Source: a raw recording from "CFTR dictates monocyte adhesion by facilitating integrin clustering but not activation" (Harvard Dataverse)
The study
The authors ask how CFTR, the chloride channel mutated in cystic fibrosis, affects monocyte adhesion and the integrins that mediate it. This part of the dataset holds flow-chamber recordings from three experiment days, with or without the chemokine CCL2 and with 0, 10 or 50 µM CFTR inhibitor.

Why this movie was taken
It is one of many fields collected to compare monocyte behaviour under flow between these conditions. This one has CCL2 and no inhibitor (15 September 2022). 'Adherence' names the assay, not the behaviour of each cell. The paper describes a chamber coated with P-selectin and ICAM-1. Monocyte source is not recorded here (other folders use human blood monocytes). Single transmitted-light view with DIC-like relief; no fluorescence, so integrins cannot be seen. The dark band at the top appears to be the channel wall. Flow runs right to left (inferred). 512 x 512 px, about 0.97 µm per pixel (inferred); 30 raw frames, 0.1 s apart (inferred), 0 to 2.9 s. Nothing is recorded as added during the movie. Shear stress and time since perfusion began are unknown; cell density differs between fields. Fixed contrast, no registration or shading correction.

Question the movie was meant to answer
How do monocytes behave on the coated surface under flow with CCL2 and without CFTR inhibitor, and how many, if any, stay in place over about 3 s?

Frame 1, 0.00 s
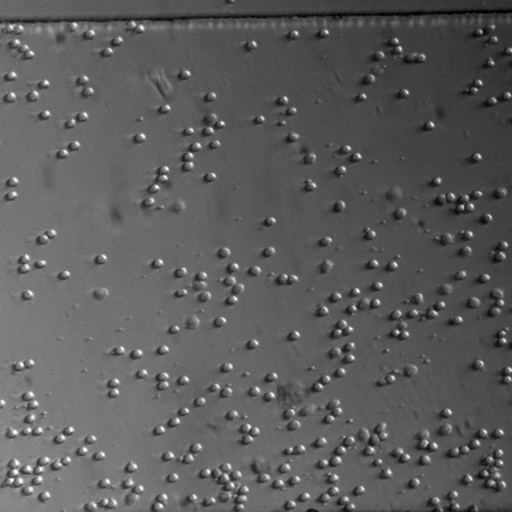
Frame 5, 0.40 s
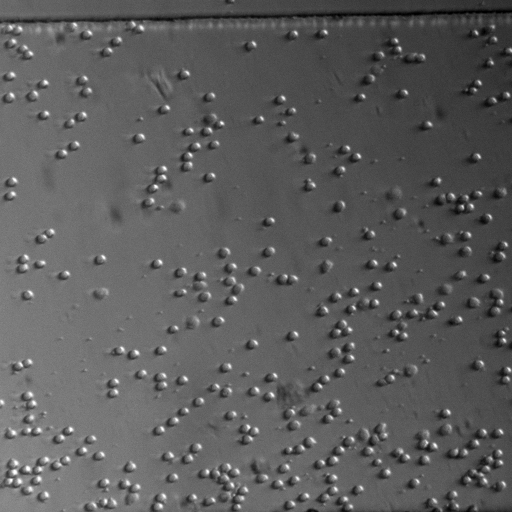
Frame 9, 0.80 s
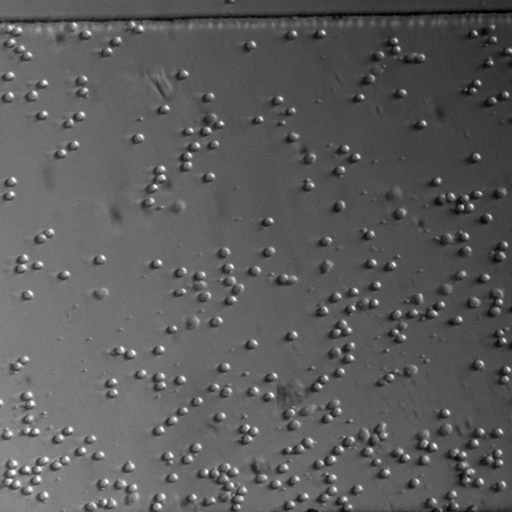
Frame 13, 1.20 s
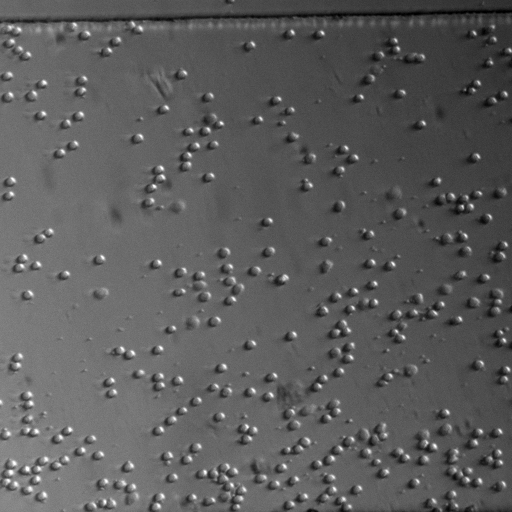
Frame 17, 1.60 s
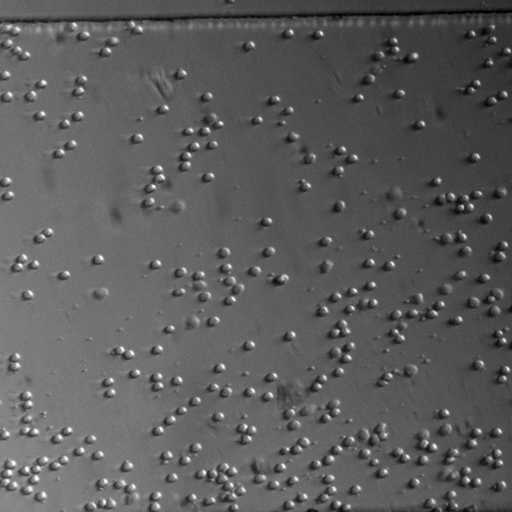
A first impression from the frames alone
Holding is concentrated upstream, opposite to a simple time-on-surface prediction. Seen: by the tracking in the summary, about half of the cells in the most upstream quarter stay within 1.5 µm over 2.9 s, against about a tenth in the most downstream quarter. Established: chemokine-driven integrin activation usually builds up during rolling, so if cells had rolled in from upstream, more arrest downstream would be the simple expectation. Inference: the reverse could reflect uneven P-selectin, ICAM-1 or CCL2, early arrest of the most adhesive cells with weaker ones passing on, crowding, or a local difference in shear. The field-wide arrest fraction would then depend on where the camera sits, which matters for comparing inhibitor conditions.

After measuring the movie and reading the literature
Stuck monocytes concentrate in one channel stretch
In what appears to be one CCL2-treated flow channel, the share of monocytes sitting still falls from 87 of 114 at the upstream end to 13 of 74 about 0.75 mm further downstream and then stays low, so how many cells count as stuck depends on where the camera was placed.

Monocytes on this CCL2 surface fall into two groups: cells that do not move and cells that creep downstream at about 2 µm/s. The first reader's claim holds: 31/59 cells in the upstream quarter stay within 1.5 µm, against 4/48 downstream. In the main movie alone, well-separated cells are too few to show it (3/9 vs 12/22, p=0.43).

The stronger evidence is that four CCL2 fields overlap as one strip of about 1.1 mm. Counting each stretch once, holding runs 17/100, 13/74, 18/82, 32/92, 51/110, 87/114 from downstream to upstream, and in separated cells 6/32 to 41/49. One site, at the right of the main movie and the left of field 2, gives 42/84 and 41/79, with 35 of 42 held cells found again. The pattern therefore belongs to the channel. Firmly held cells show no drift.

Could handling of the data make it? The movies are unregistered, unaveraged raw frames in a single focal plane, so projection and averaging are not involved. A 3-s excerpt can call a briefly paused cell "held", but re-finding the same cells in other files argues against this for most of them. It could not place them upstream.

Only one strip was counted. Fields 7 and 5 alone show no gradient, and no independent CCL2 channel without inhibitor was available. Whole fields range from 36/225 to 163/277 held within the same condition, so overlapping fields are not independent replicates.

The cause is untested. Quick, lasting arrest would pile up stopped cells upstream, so "more rolling, more arrest" is not truly contradicted (inference). An uneven surface (40%) and early arrest with depletion (38%) are nearly tied. The mid-line excess, in six of six sixths, favours the surface, but is missing in the inhibitor field. Slower upstream rolling fits both and is significant within only one of six movies.

Controls, placed by three marks each, are single fields: without CCL2, 6/95 held; with 10 µM inhibitor, 138/181, mapping to the upstream part and at least as high as the uninhibited cells there. This shows why conditions should be compared at matched positions; it does not test the inhibitor.

The source paper could not be opened. The nearest paper read in part, PMC6008471, maps adhesion by position in a different geometry. From memory, inlet-distance effects are a known kind of problem. Value: mainly a sampling warning.

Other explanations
1. Early arrest plus accumulation on a uniform surface, with poor arresters passing on: about 38%. For: the held share falls then levels off; switching is rare (6 of 517 rollers stop, 5 of 302 held cells start, over about 2 s, four fields with overlap counted twice); stopped cells are re-found. Against: mid-line effect. Needed test, not possible here: time series from first perfusion and re-perfusion of downstream rollers.
2. Loading history, such as cells settled at low flow before recording: about 16%. Start of flow is unrecorded. Differences between file times alone cannot explain it, since the gradient lies inside single 3-s movies.
3. Local shear: about 4%. Held share is lower near side walls, where shear should be lower (established); height unknown.
4. Crowding: about 2%. Not excluded in the main movie alone (p=0.43), but the strip gradient stands in separated cells (6/32 to 41/49).
5. Optics, drift or tracking: <1%.

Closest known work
Nearest paper opened: PMC6008471 (passages). Same: leukocyte adhesion mapped by position in a microfluidic device. Differs: channel expansions, doublets and extensional stress. Left as new: a durable held/rolling gradient along a CCL2 channel, proven by overlapping fields. Others opened in passages only: PMC13685610 (follow-up citing the CF-monocyte result; no position map seen); PMC3392659 (chemokine cues for arrest; no position map seen); PMC8230032 (tether mechanics). Not opened: PMC3656870 (abstract), fast THP-1 binding on VCAM-1 with MCP-1 (CCL2). From memory only, untested: older work on capture versus distance from the inlet; searches 22, 27, 29 did not return it.

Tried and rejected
Unfiltered tracks counted debris and wall beads as held, corrected in a check. Time between files from roller displacement: main to field 2 16 s, match 0.30 vs shifted-null maxima 0.07-0.20 (suggestive); main to field 7 within null; 7 to 5 0.17 vs 0.15 (marginal); no file order claimed. Correlation failed to register the no-CCL2 and inhibitor fields; three hand-picked marks each fitted to <1 px, but that is a thin check. Re-rise at the downstream end: tested, not significant, dropped. Final literature search refused for quota.

